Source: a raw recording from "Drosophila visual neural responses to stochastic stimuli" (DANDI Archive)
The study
The authors alter ion channel expression in single cell types of the fly's motion-detection circuit and ask how the timing of excitatory and inhibitory inputs relates to the speed tuning of motion detection. Mi1 neurons are excitatory medulla inputs to the direction-selective T4 cells.

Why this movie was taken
It is one of many recordings, from control and manipulated flies, collected to measure neural responses to visual stimuli; it was not chosen for what it shows. A living female Drosophila melanogaster with a dominant-negative eag potassium channel in Mi1 (Mi1_GC6f_eagDN) is imaged by two-photon microscopy (930 nm) in the optic lobe. One grey panel shows GCaMP6f in Mi1, brighter when calcium rises. No structures are labelled. The session used visual stimuli, but what was shown and when during this clip is not stored. The clip is an excerpt (raw frames 2845-3624 of 10105), 0-59.69 s on its own clock, 195 frames about 0.31 s apart, each averaging 4 raw frames, so fast changes are blurred. Times assume the stated 13 Hz rate (the series header says 3 Hz, taken to be an error). Frames appear already motion-corrected, which can leave black margins and jumps; bleaching is uncorrected. Light smoothing, fixed contrast, 2x enlargement; orientation may be rotated or mirrored. Scale not recorded. Horizontal stripes or uniform flicker are probably stray stimulus light.

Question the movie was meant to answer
Does calcium in these Mi1 neurons change during the visual-stimulus session, and if so where and with what time course?

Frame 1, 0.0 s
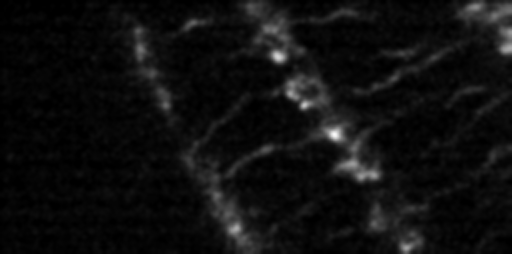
These are Mi1 neurons, columnar cells that cross the fly's medulla, roughly one per visual column, each reporting brightness at one point in space. Known anatomy gives Mi1 arbors in layers M1, M5 and M9/10. In bright-to-dark terms, photoreceptor signals reach Mi1 largely through L1. Light increments reduce L1's inhibitory glutamate release, so Mi1 depolarizes, calcium enters, and its cholinergic output excites T4 dendrites in M10. Here the cells carry dominant-negative eag, which should weaken a voltage-gated potassium current and may change how quickly the membrane repolarizes. The experiment asks whether that alters response timing, although GCaMP6f reports calcium rather than voltage, and there is no control in this clip.

The frame shows two arbor strata spanned by thin neurites, with part of a third at one corner. The middle stratum is probably M5, where separate clusters, some ring-like, suggest individual columns; which outer stratum is M1 and which M9/10 is uncertain. Broken neurites, as in the close-up, probably leave the optical plane. GCaMP6f is brightest in several middle-stratum varicosities and dim in the connecting neurites, but expression, membrane packing and focus contribute too. One frame therefore gives a starting pattern, not evidence that any cell is responding.

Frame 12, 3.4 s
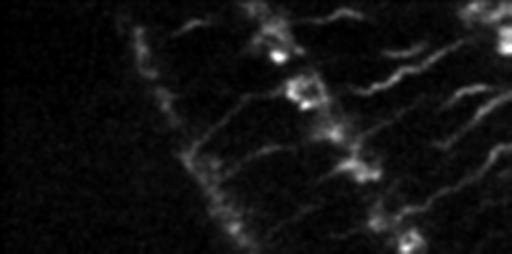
The Mi1 population does not change in unison, and one column probably raises its calcium. GCaMP6f in the lowest middle-stratum cluster roughly doubles by 2.2 s and then eases, and the neurite that seems to lead to it follows almost step for step. The varicosity below the ring-like cluster instead dims, mostly in the first second. An arbor and its neurite moving together while neighbours do not fits depolarization of a single cell. Mi1 cells sample separate points in space, so a patterned stimulus could do this, as could spontaneous activity.

The arbor at the edge of the third stratum also brightens by 1.2 s, but it lies at the border of the field, where slight tissue movement would matter. Neurites between the middle and third strata wax and wane and are bright at 3.4 s, while one neurite toward the opposite stratum fades.

Stray-light stripes, present from the start, fade at about 3.1 s and the dark background begins to fluctuate from frame to frame. The screen therefore probably changed from steady to flickering light then, after the lowest cluster's rise.

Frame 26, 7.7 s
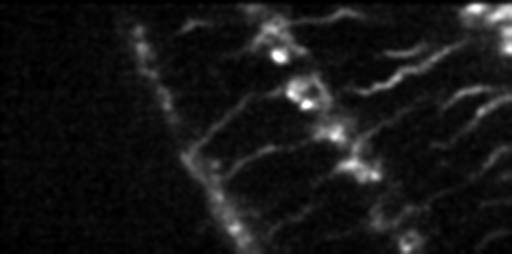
The Mi1 population now shows two patterns while the light probably flickers: shared fluctuations, and a decline in one column. Most arbors and neurites dim at about 4.0 s, recover by 4.9 s, dim again around 5.2-5.8 s and then climb to 7.7 s. In that last climb GCaMP6f gains about half in the ring-like cluster, and the lower part of the fully visible outer stratum gains about as much. Calcium rising together across columns and strata is what widespread light increments relieving L1's inhibition would produce. Margins appear from 3.7 s onward, so the tissue also moved within the plane, and some shift in depth is possible.

Against that background, the lowest middle-stratum cluster and the neurite leading to it lose signal and end dimmer than at 3.4 s. They fall together, as they rose together, which favours calcium falling in one cell over a new optical section, although the arbor beside the cluster also changes outline. No effect of the eag manipulation can be inferred.

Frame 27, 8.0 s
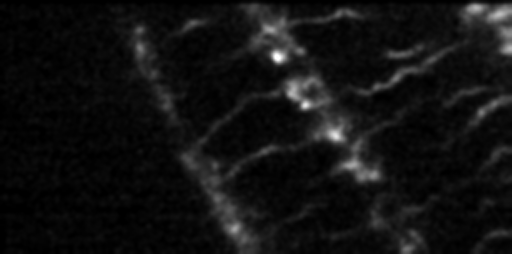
Mi1 calcium probably falls across all three strata as the flickering light stops. Within about 0.3 s GCaMP6f drops by roughly a quarter in the ring-like cluster and the forked arbor below it, by 30-40% in neurites toward the third stratum, and by 10-25% in the fully visible outer stratum and the neurites running to it. At this same step the stray-light stripes return and the background stops fluctuating, about 5 s after flicker began, so the screen probably became steady. Stray light is too faint to account for the loss itself.

Flicker would supply repeated light increments that relieve L1's inhibition. In other work, Mi1's calcium response to a maintained light step is transient and settles to a plateau within 2 s (PMC6845231), so losing those increments should lower calcium.

The strand along one side of the ring-like cluster fades while an arch appears within it, and the lowest cluster becomes less compact, so a small depth shift may add. The ring and forked arbor nevertheless change pattern no more than between most consecutive frames, so calcium is the better explanation for the shared drop.

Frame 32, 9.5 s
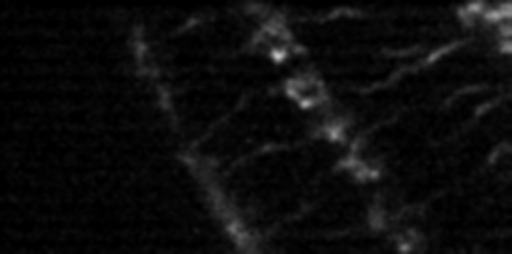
Mi1 calcium probably keeps falling across the population during the first 1.5 s of steady light. From 8.0 to 9.5 s GCaMP6f declines by about a third or more in the ring-like cluster, the varicosity cluster below it, the forked arbor beyond, most neurites and the fully visible outer stratum. The third-stratum arbors lose less, about 15-30%. Outlines are largely kept. A decline shared by all three strata suits calcium clearing from many Mi1 cells after flicker ends, with L1's inhibition no longer repeatedly relieved. The stray-light stripes persist throughout, so no further change of the screen is needed to explain it, although what the fly saw is not recorded.

The lowest cluster has its own course: it nearly vanishes at 8.6 s and partly returns by 9.2 s, and its neurite dims and recovers with it. That could be calcium in one column, but slight movement in depth remains possible there.

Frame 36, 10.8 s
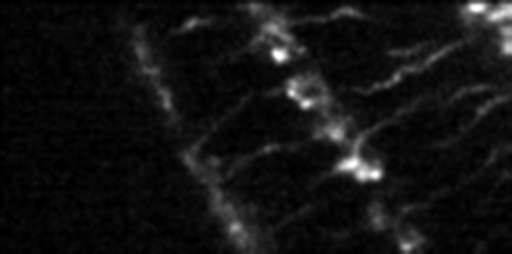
Calcium probably rises in one Mi1 column far more strongly than in its neighbours. From 9.5 to 10.8 s GCaMP6f in the forked middle-stratum arbor climbs at every step and nearly triples, while its stalk and neurite roughly double with it and the outline is kept. Arbor and neurite rising together fits depolarization of a single cell, and this is the clearest calcium candidate so far.

The rest of the population recovers too, but by less: about 40-70% in the ring-like cluster, the cluster just above the forked arbor, the third-stratum arbors and the fully visible outer stratum. A modest shared rise therefore underlies the local one. Refocusing could add to the shared part, but a depth shift is unlikely to single out one arbor with its neurite.

Stray-light stripes show that the screen was probably steady, so widespread flicker does not explain the rise. A local light increment relieving L1's inhibition in this column, or spontaneous activity, could. Whether altered repolarization slows the climb cannot be judged from this clip.

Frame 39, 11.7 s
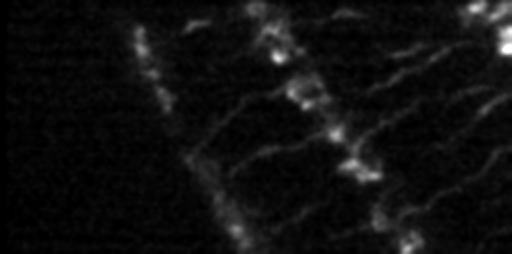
Calcium in the forked middle-stratum arbor probably falls back after its climb, as part of a wider dip. GCaMP6f there holds high at 11.1 s while its stalk and neurite brighten further, then drops by about 40% at 11.4 s, with stalk and neurite losing about 30% and the outline largely kept. The ring-like and lowest clusters lose about 30% in the same step, the cluster between ring and fork about 17%, and the fully visible outer stratum 13-20%. The stray light does not change state here, so no switch of the screen accounts for it.

The time course is a caution: a brief calcium transient usually makes GCaMP6f rise quickly and decay more slowly, whereas this arbor climbed for over a second and fell within about 0.3 s. Sustained drive that suddenly stopped could do that. A margin also appears at 11.4 s, and the outer stratum then brightens at one end while fading farther along, so movement probably contributes to the shared dip. It explains less well why the forked arbor loses most, so the single-cell depolarization remains the best reading.

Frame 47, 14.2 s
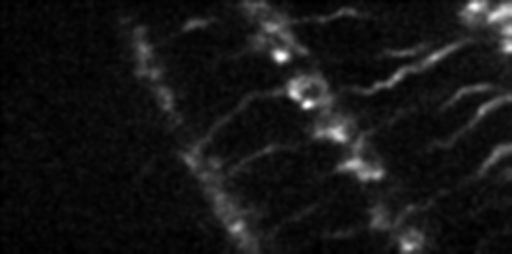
Calcium probably rises in several Mi1 compartments as flickering light returns. The stray-light stripes vanish at 12.9 s and the background fluctuates again, about 5 s after the steady period began. Between 12.6 and 13.2 s GCaMP6f gains about 40% in the ring-like cluster and in the long neurite beside it, and doubles in the arched segment near the third stratum. The fully visible outer stratum gains about 20-50%, while the forked arbor barely changes. A fall when flicker stopped and a rise when it restarts fit Mi1 calcium following the light, with flicker's increments repeatedly relieving L1's inhibition.

The long neurite, which seems to run from the ring to the third stratum, brightens most only at 14.2 s, when the ring is no brighter, so it may belong to another cell. The ring's clearer process runs toward the outer stratum. The forked arbor's neurite likewise passes beside the arched segment rather than clearly joining it, and two cells with different calcium would explain why only the arch brightens.

Between 12.0 and 12.6 s the third-stratum arbors and lowest cluster dim and the cluster below the ring spreads, so some movement in depth is probable.

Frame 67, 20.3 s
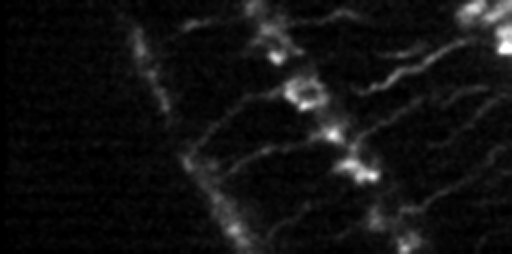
Mi1 calcium probably stays high while the light flickers and falls when it stops. GCaMP6f peaks at about 14.5-15.4 s, dips near 16.0-16.6 s and peaks again at 17.5 s in the ring-like arbor, the arched segment, the long neurite beside the ring and the fully visible outer stratum. At 17.8 s, as the stray-light stripes return, the ring and the outer stratum lose 20-26% and the arched segment and long neurite about a third. This repeats the fall at 8.0 s and now includes the outer stratum clearly.

During the steady light that follows, single columns rise on their own. The lowest cluster and its neurite brighten together at 19.7-20.0 s and are falling by 20.3 s, just as the forked arbor and its neurite reach a peak; the ring does not follow. Arbor and neurite changing together in separate columns suits local calcium rises, from patterned light or spontaneous activity.

The third-stratum edge also brightens late, but a margin returns with it, so movement may explain that. The forked arbor's longer visible neurite still does not line up with the arched segment, which supports their being separate cells.

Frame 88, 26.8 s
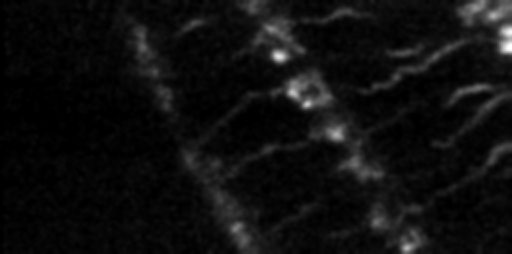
Two Mi1 populations diverge as the light returns to flicker. The stray-light stripes fade at 23.1 s, and in that step GCaMP6f rises by a third in the ring-like arbor, by about 45% in the long neurite beside it and by 60% in the arched segment near the third stratum. The ring had dimmed from 20.3 to 22.8 s under steady light; it peaks at 24.3 s and eases by 26.8 s, its outline kept. This is the second rise at a switch to flicker and fits calcium driven by light increments.

The cell with the forked middle-stratum arbor does the opposite. Its signal drops by 21.5 s, partly recovers by 23.1 s, then declines to its lowest at 26.8 s, with stalk and neurite nearly lost. Arbor and neurite fading together suits falling calcium in one cell, perhaps because its column receives different light, though sliding out of the optical plane is possible.

At 21.5 s the forked neurite passes close to the arched segment, but the two change in opposite directions, as separate cells would. That difference therefore does not require tilt or movement in depth.

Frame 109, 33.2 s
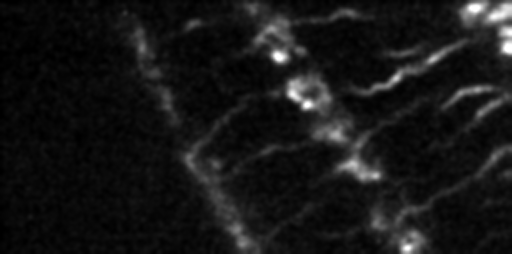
Under steady light, calcium probably rises in the Mi1 cell with the lowest cluster; when flicker returns, other cells respond. The stray-light stripes reappear at 28.0 s with little shared fall this time. The lowest cluster and its neurite then brighten together, first at 28.9 s and again at 30.8-32.0 s, to about twice their level at 28.0 s, as depolarization of one cell should produce.

At 32.9 s the stripes vanish, and between 32.6 and 33.2 s GCaMP6f increases by nearly half in the ring-like arbor and by about 85% in the long neurite beside it and in the arched segment. The fully visible outer stratum gains about 20%, whereas the forked arbor does not rise. This third rise at a switch to flicker supports increments relieving L1's inhibition. The ring and long neurite respond together here, but shared light could do that to separate cells.

The forked arbor recovers gradually from its low at 26.8 s to about 32.6 s, with its neurite reappearing. Its own calcium or a drift back into the optical plane could do this. The cluster below the ring spreads by 33.2 s, so some movement remains.

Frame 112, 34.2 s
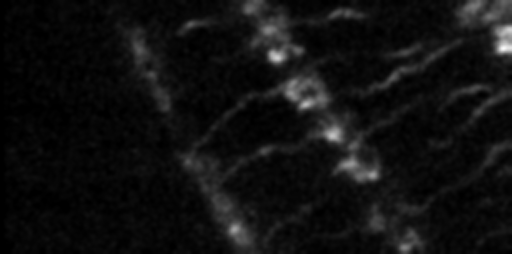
Calcium probably falls across several Mi1 columns while the tissue also shifts. GCaMP6f holds to 33.5 s, then drops by 33.8 s and further by 34.2 s. The ring-like and forked arbors lose somewhat over a quarter, and the long neurite, the arched segment, the lowest cluster and the third-stratum corner about half or more; the fully visible outer stratum loses only 10-20%. The stray light is still flickering, so the end of flicker is not the cause. A darker passage within the flicker, restoring L1's inhibition, could be, and a fall over about 0.6 s is plausible for this indicator.

Movement contributes as well. A margin appears at 33.8 s, the cluster below the ring becomes compact again, the forked arbor opens into a more ring-like outline, and neurites toward the outer stratum become more continuous. These are changes of shape that calcium would not make. Because the decline spans columns, it follows the shared rise at 33.2 s rather than marking the end of one cell's response.

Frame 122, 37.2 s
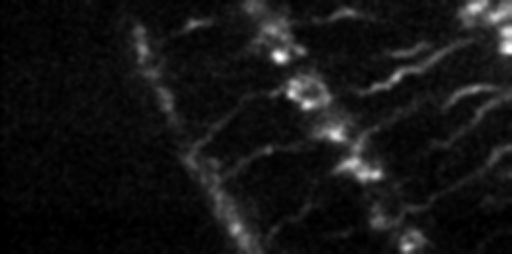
Calcium probably recovers across several Mi1 columns and all three strata while the light is still flickering. GCaMP6f keeps falling to about 35.1 s in the neurites toward the third stratum, then climbs, most sharply at 36.3-36.6 s. Between 34.8 and 37.2 s the forked arbor and its neurite nearly double, the arched segment and the long neurite beside the ring gain about 80%, and the ring-like arbor about 30%. The fully visible outer stratum rises by a similar 30-40%, and the neurites running to it by 50-75%. Such a shared rise is what widespread light increments relieving L1's inhibition could produce. The forked arbor and arched segment brighten together here because the whole population does, so this does not show that they belong to one cell.

Movement still contributes. The third-stratum varicosities at the border of the field nearly vanish at 35.1-35.7 s and return by 36.3 s, and the forked arbor has lost the ring-like outline of 34.2 s. No response timing can be tied to eag.

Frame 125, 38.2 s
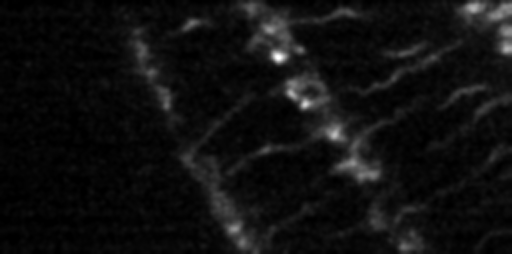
Calcium probably peaks and then falls across Mi1 columns as the flicker stops. GCaMP6f rises to 37.5 s, then drops by 37.8 s, just as the stray-light stripes return, and further by 38.2 s. The forked arbor, the arched segment, the long neurite beside the ring and the lowest cluster lose about half in those 0.6 s. The ring-like arbor loses a quarter, and so do the fully visible outer stratum and most processes running to it. Outlines are largely kept. Mi1 has thus fallen together at the end of flicker here as at 8.0 and 17.8 s, which supports calcium dropping when light increments no longer relieve L1's inhibition.

Some movement in depth probably contributes. The cluster below the ring loses its diffuse surround and the lowest cluster blurs at 38.2 s. The bright varicosity above the ring dims by less, about 17%, although clipping could hide part of its change. Without a control in the clip, the decay cannot be linked to eag.

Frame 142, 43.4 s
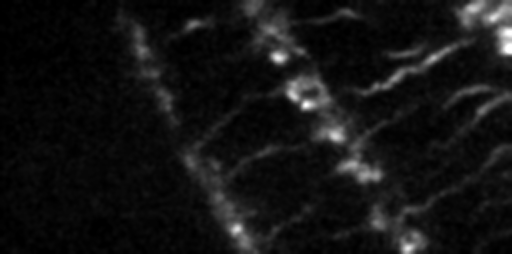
Calcium probably rises first in single Mi1 columns under steady light and then more widely as flicker returns. The forked arbor brightens briefly at 40.0-40.3 s. From 41.8 s GCaMP6f in the lowest cluster and its neurite more than doubles to a peak at 42.8 s, and the forked arbor and its neurite rise again by 42.5 s. Arbor and neurite rising together fits depolarization in each of these cells.

The ring-like arbor is low at 41.8 s, brighter by 42.5 s, and higher again at 43.4 s, after the stray-light stripes fade at 43.1 s; the long neurite beside it doubles over the same time. Part of this rise therefore precedes the switch and part may follow it. The fully visible outer stratum joins weakly, its lower part gaining about a third from 41.8 s, and the varicosity above the ring recovers from a dip without exceeding its level at 38.2 s.

A margin from 39.7 to 43.1 s and broadening of the cluster below the ring show that movement still contributes. The forked neurite fades as the arched segment brightens at 43.4 s, again as separate cells would. No eag effect can be shown.

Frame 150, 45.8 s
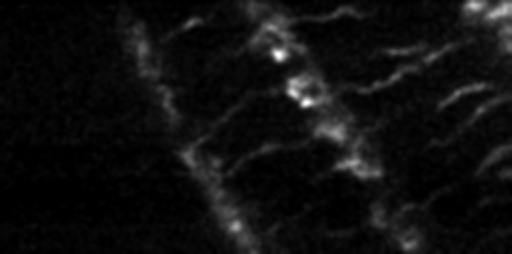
Calcium probably peaks at different moments in different Mi1 compartments while the light flickers. The ring-like arbor and the fully visible outer stratum's lower part rise to about 44.3 s, the latter by a fifth, and the arbor around the varicosity above the ring becomes brighter and better defined. Meanwhile the lowest cluster and the third-stratum varicosities stay high only to 43.7-44.0 s and then fall steeply. A ring cell that shares calcium with the outer stratum, where its clearer process leads, would explain their joint peak.

The ring stays bright to 45.8 s while the long neurite beside it dims by about a third. That mismatch again suggests separate cells rather than one cell tilting, although compartments of one cell can differ in calcium. The forked arbor and its neurite lose signal by 45.8 s, the neurite nearly vanishing, and the arched segment is also lower than its peak at 43.7 s. These staggered falls suit columns seeing different light, with refocusing possible; the varicosities, lying at the border of the field, are the least certain.

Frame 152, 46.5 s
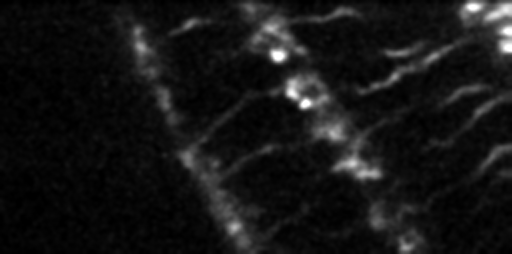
Calcium probably rises across much of the Mi1 population within about 0.6 s while the light flickers. From 45.8 to 46.5 s GCaMP6f gains about 20% in the ring-like arbor, 40% in the forked arbor, 60% in its neurite and nearly 50% in the long neurite beside the ring. The fully visible outer stratum gains 20-45% and the neurites running to it about 25%. A widespread light increment relieving L1's inhibition could raise calcium in all of these together. The forked neurite, nearly lost at 45.8 s, reappears with its arbor, as one cell depolarizing would make it.

Two compact third-stratum varicosities change far more, nearly tripling, and most of that comes in the last step. GCaMP6f can brighten this fast, but the varicosities lie at the border of the field and become sharply separated as they brighten. The pattern there changes more than between almost all other frames, so entry into view or into the optical plane is the likelier cause of the excess. The lowest cluster also resolves into a small ring, another sign of slight refocusing.

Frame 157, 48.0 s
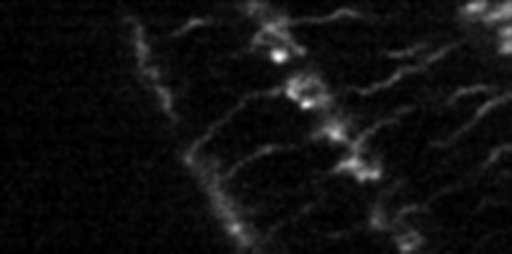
Mi1 calcium probably falls across the population as the flicker stops. GCaMP6f stays high to about 47.1 s in the ring-like arbor, the varicosity above it and the fully visible outer stratum, then eases. In the step to 48.0 s, as the stray-light stripes return, the ring and the outer stratum lose 15-18%, the forked arbor a quarter, and the long neurite and arched segment about a third, with outlines largely kept. This is the fourth shared fall at a switch to steady light, after 8.0, 17.8 and 37.8 s; at 28.0 s the loss was confined to fewer processes. The repeated timing favours calcium dropping once light increments no longer relieve L1's inhibition.

The third-stratum varicosities that flared at 46.5 s peak at 46.8 s and decline at each step to 48.0 s, remaining two distinct spots. A rise within 0.3 s and slower fall resembles a GCaMP6f transient, but their place at the border of the field leaves movement equally possible, and clipping hides the true peak.

The cluster below the ring tightens and the forked arbor's stalk sharpens, so a little refocusing persists. No eag effect can be shown.

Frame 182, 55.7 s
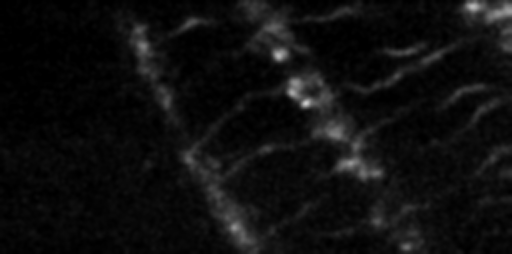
Calcium probably peaks at different times in neighbouring Mi1 columns, first under steady light and then as flicker returns. The shared fall continues to 48.6 s. The cell with the forked arbor then gives the strongest signal: from 49.2 s GCaMP6f in its arbor more than doubles by 50.2 s, its stalk and neurite peak by 50.5 s, outlines are largely kept, and by 51.7 s the arbor has halved. The lowest cluster and its neurite instead peak at 49.2 and 52.9 s. These whole-cell rises, staggered between neighbours, occur while the stray-light stripes mark a probably steady screen, so widespread flicker does not cause them; local light increments or spontaneous activity could.

Most compartments are low at 51.7 s, including the fully visible outer stratum. The stripes fade at 53.2 s, and the arched segment brightens at once, followed by the ring-like arbor at 54.2 s and the long neurite at 54.5 s, a weaker response than at earlier switches to flicker.

The ring's lower strand is redrawn at 54.5 s, so movement persists. By 55.7 s the lowest cluster and third-stratum varicosities have faded, while the outer stratum is brighter than at 51.7 s.

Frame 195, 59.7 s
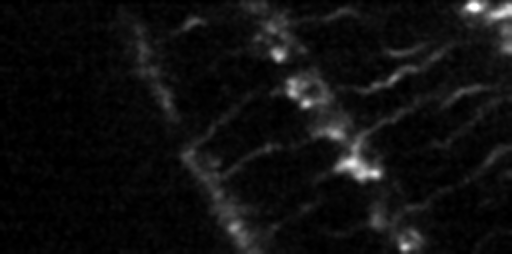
Calcium probably rises in the Mi1 cell with the forked arbor as the clip ends. Its GCaMP6f is lowest at 57.5-57.8 s, jumps at 58.2 s, dips at 58.8 s and is highest at 59.4-59.7 s, with stalk and neurite about doubling and the outline largely kept. Arbor and neurite rising together fits depolarization, as at 50.2 s. The stray-light stripes return at 58.2-58.5 s, so most of the climb falls under probably steady light. The ring-like arbor instead peaks at 56.9-57.2 s, during flicker, along with the varicosity above it, and is lower by 57.8 s, before the switch.

Refocusing may contribute: the lowest cluster becomes a clearer ring and the fully visible outer stratum's upper part fades. The forked neurite approaches the arched segment but passes beside it, and the two do not brighten together.

Across the clip, the ring, the long neurite and the arched segment average 21%, 28% and 41% more signal during flicker than during steady light, while the forked and lowest cells show no reliable difference. Mi1 calcium thus probably follows the light in some cells and varies separately in others; no eag effect can be shown.

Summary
Mi1 neurons cross the medulla, roughly one per visual column. Light increments make them depolarize, largely by relieving glutamatergic inhibition from L1, with GABAergic inhibition also shaping the response in other work (PMC6845231); their cholinergic output then excites T4. These cells also carry dominant-negative eag, which should weaken a potassium current.

Three arbor strata joined by neurites stayed recognizable; the middle one is probably M5. GCaMP6f fluctuated without a lasting trend. Stray light alternated between a steady, striped state and a fluctuating one, about 5 s each, so the screen probably switched between steady and flickering light. Mi1 fell together when flicker stopped, at 8.0, 17.8, 37.8 and 48.0 s, less uniformly at 28.0 s. The ring-like arbor, the long neurite beside it and the arched segment rose when it restarted, at 12.9-13.2, 23.1 and 32.9 s, less cleanly at 43.1 and 53.2 s. The forked cell rose on its own by 10.8, 20.3, 50.2 and 59.4 s, and the lowest cluster at 2.2, 20.0, 30.8-32.0, 42.8 and 52.9 s, each with its neurite. Margins and redrawn outlines, as at 11.4 and 33.8 s, show that movement also contributed.

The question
Yes, probably: Mi1 calcium changes with the session's light. During flicker, signal averaged 21% higher in the ring-like arbor, 28% in the long neurite and 41% in the arched segment, in a pattern that repeated across five cycles. Movement margins were equally common in both states and do not explain it. Changes at switches took about 0.3-0.6 s. The fully visible outer stratum joined most shared falls and many rises, but its average difference (4-8%) was not distinguishable from chance. The forked and lowest cells showed no reliable difference between states; their arbors and neurites rose together over about 0.3 s to over 1 s. What the screen showed is inferred only from stray light. The same alternation appeared in a control fly, whose Mi1 signal was about 13% higher during flicker, so the response does not depend on eag loss, and one fly per condition cannot show whether eag alters its size or timing.

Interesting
1. Some Mi1 cells follow the 5 s alternation. Flicker gives repeated increments, whereas Mi1's response to a maintained light step settles to a plateau within 2 s (PMC6845231). Across single recordings the gain during flicker was 2-20% in eag-DN flies, 13% in a control and 51% with slowpoke overexpression, too few to rank. Confidence is high for the alternation, moderate that it drives these cells. Record screen timing with a photodiode and compare many flies per genotype.

2. The forked and lowest cells rise separately, mostly during steady light, while the ring cell follows flicker. Different receptive fields, patterned light or spontaneous activity could do this. Confidence is moderate for independent single-cell signals, low for their cause. Map receptive fields with local flashes, co-imaging a calcium-insensitive red marker.

3. The forked neurite and the arched segment almost meet, yet share no signal once the common fluctuation is removed; the ring likewise tracks a process to the outer stratum rather than the long neurite beside it. They are probably separate cells, so opposite changes between them need no tissue tilt. Confidence is moderate. Label single Mi1 cells sparsely and image fast volumes.

